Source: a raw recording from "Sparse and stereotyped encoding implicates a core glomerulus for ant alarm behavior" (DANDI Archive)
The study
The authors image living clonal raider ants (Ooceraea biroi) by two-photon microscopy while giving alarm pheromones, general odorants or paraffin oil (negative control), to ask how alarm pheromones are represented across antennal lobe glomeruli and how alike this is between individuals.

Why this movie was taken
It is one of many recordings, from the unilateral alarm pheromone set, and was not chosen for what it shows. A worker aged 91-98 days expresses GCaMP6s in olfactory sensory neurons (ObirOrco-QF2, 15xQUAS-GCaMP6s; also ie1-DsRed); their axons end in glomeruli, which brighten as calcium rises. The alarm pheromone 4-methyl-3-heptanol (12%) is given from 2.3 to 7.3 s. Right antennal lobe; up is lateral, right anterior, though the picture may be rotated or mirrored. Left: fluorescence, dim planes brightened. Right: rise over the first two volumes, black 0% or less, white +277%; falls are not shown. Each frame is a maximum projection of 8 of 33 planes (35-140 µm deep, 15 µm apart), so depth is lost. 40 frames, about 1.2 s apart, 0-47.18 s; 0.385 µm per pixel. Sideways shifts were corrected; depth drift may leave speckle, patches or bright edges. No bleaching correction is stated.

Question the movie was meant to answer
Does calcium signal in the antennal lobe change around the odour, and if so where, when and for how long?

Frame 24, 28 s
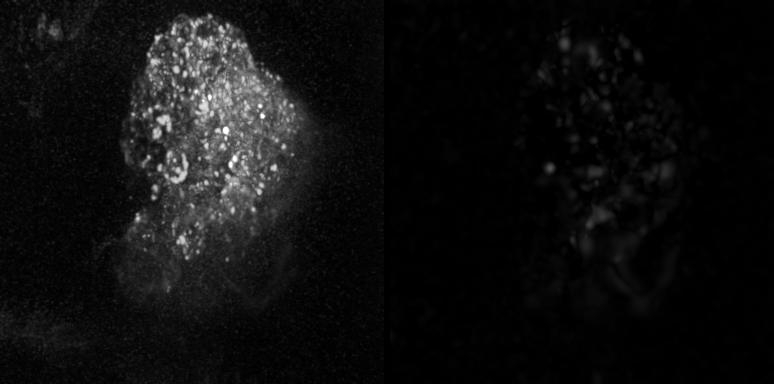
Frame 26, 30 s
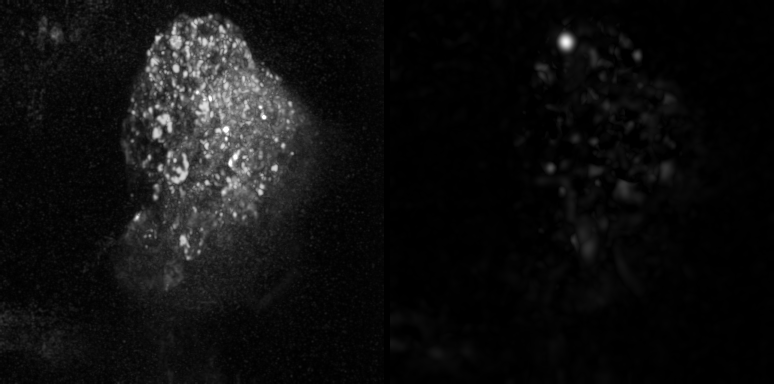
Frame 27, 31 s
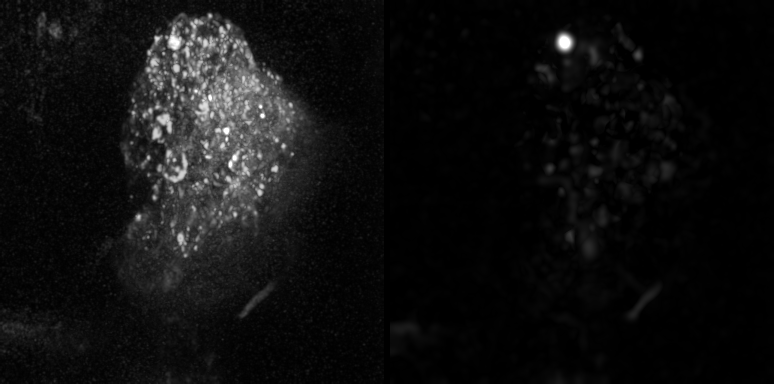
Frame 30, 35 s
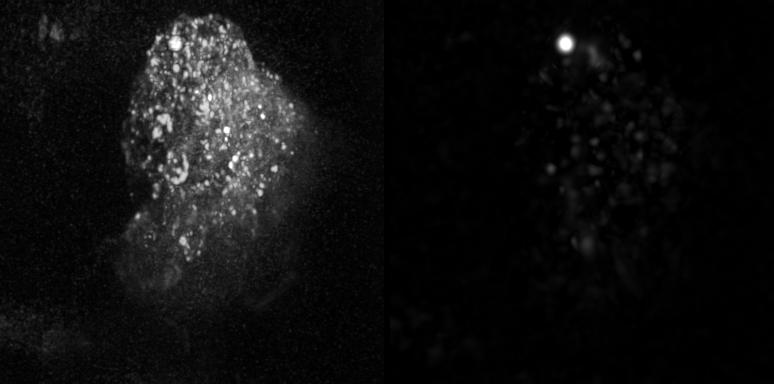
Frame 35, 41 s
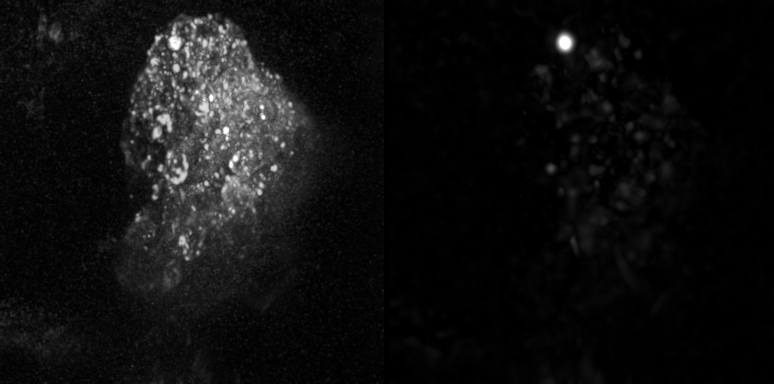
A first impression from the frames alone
One tiny unit ramps over several volumes, then stays at very high GCaMP6s signal to the end. Seen: nothing stands out here until 28 s. The unit then climbs through 29 and 30 s, saturates the change map by 31 s and stays white to 47 s, bright in the raw signal too, while the rod, V-shaped bands and distant tissue come and go. It keeps its size and place, and its neighbours do not join. Known: GCaMP6s would decay within seconds after one brief burst. Inference: sustained firing of one receptor class, a plateau-like or failed-clearance state in one terminal or very small glomerulus, or photodamage-like calcium overload. It starts about 21 s after the pulse, so it cannot be assigned to the odour. A bright body lastingly moved into a plane remains possible.

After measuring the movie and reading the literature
One tiny ant-brain spot brightens and stays
In one of six recordings, about 20 seconds after a puff of alarm scent ended, a single 5-micrometre spot in a living ant's smell centre became nearly four times brighter within about 4 seconds and stayed bright to the end; a lasting calcium rise is the likeliest reason, but this is untested, and a bright body moving up or down into view cannot be ruled out.

What cannot be settled comes first. The movie projects 8 of 33 planes, 15 µm apart. A 5 µm body could hide between planes and rise into one, so excerpting and projection could have produced a sudden appearance. The unprojected stack would decide this and is not available; nor are trial order, a red channel or a damage marker.

What is seen is firm. In this one recording, 1 of 6 opened, one spot near the lateral end of the antennal lobe is dark for 27 s, brightens over about 3.6 s from frame 24 (20.5 s after the odour ended), and stays bright until recording stops, nearly 16 s later. It is 4.9 µm across and rises 3.8-fold. The change map is clipped, but the less saturated edge of the spot is flat as well, so the plateau is real. The surrounding puncta neither brighten nor shift by more than half a pixel, and their pattern correlates at 0.983 before and after. No comparable bright body vanishes in the projected planes.

The spot is absent in the other trial of this ant with the same odour, and in a third trial where alignment is poorer; none of the five other movies has a match. It is therefore not shown to be an odour response.

I tested whether one fixed body simply brightened, by adding the final shape, dimmed, to 18 earlier frames. Frame 24 fits. At frame 25 the body is shorter than predicted, and at frame 26 its centre is about 1 px off. Its later jitter is slightly larger than the surround's and not clearly tied to it. Local correlation also dips at frames 23-24, within the earlier range. No dim body is visible beforehand. These count against simple in-place brightening, though uneven filling could explain them, so I lowered that reading from 70% to 65% and raised displacement in depth to 22%.

Cause is untested. Injury or calcium overload in one swelling is my largest single reading, about 35%, because the lab's companion protocol cuts a window over the lobe and scans it in many trials. The nearest paper opened describes stuck-bright GCaMP6s neurons in injured mouse slices. Against it, cut fly dendrites spread the signal and recover within 15 s. Sustained firing, a healthy plateau and non-calcium brightening remain possible.

What would be new is only the watched onset in a living ant, if the event is of that kind. The source paper could not be opened. The companion analysis averages frames 9-14 and would miss this event. One unrepeated spot of unknown cause has modest interest.

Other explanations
(1) Bright body (blood cell, debris, fragment) moving in depth into a projected plane: about 22%. For: only 8 of 33 planes used, 15 µm apart, so a 5 µm body can hide between them; body shorter at f25 and about 1 px off at f26; no visible precursor (radial profile before onset nearly flat). Against: no sideways track, surround unchanged, then holds still.
(2) Sustained or very late firing of one receptor class in a tiny glomerulus: about 17%, part of the 65%. For: local, stable surround. Against: begins 20.5 s after pulse end; absent in 1 of 1 same-ant same-odour repeat. 
(3) Plateau or failed clearance in one healthy terminal: about 13%, part of the 65%. For: fast switch, flat plateau. Against: nothing separates it from injury.
(4) Non-calcium brightening (pH, photoproduct): about 7%. No test available.
(5) Tissue drift, display or registration artefact: about 6%. Against: stable surround, plateau in the less saturated edge. For: local correlation dips at f23-24, within the earlier range.

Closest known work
Nearest opened: PMC11232372 (passages). Same: GCaMP6s-filled, calcium-overloaded neurons that ignore evoked activity, near injured surfaces. Differs: mouse slices, cell bodies, cell death measured; the passages read do not show one compartment switching over seconds. Left as new: only the watched onset, in a living ant, and only if it is the same kind of event.
PMC3264548 (passages): laser cut of a fly dendrite gives about 200% rise within 2 s. Same: fast rise in an insect sensory neuron. Differs: known cut, spreads, recovers in 15 s.
PMC7508847 (passages): calcium-rich spheroids on injured axons. Same: rounded swelling. Differs: cultured mouse neurons, known injury, slower.
PMC5960692 (passages): prolonged and off odour responses in fly receptor axons. Differs: glomerular, repeatable, tied to odour onset or offset.
PMC13733831 (abstract only): spontaneous receptor-neuron events in pupae of this ant. Differs: developmental; repeated or rhythmic events.
PMC11265976 (passages): same preparation; no such event in the passages read.

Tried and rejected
Clipping as cause of the plateau: rejected. Sideways tissue shift: rejected; whole lobe within about 0.4 px, surround within 0.5 px. Vanished neighbour in the projection: none of matching size. Pre-existing dim outline: looked for, not shown. Strictly fixed shape: not upheld at f25-26. Comparable event elsewhere: largest step 0.64 here, next 0.34 in the same ant with 6-methyl-5-hepten-2-one, an extended ring brightening from about f8 during the odour window, which shows that the search finds real sustained signals; other large steps are extended, weaker or with changing surroundings. First cross-movie alignment failed on a software argument and was redone. Dropped from my first report: that the spot moves with tissue jitter, which a check does not support.

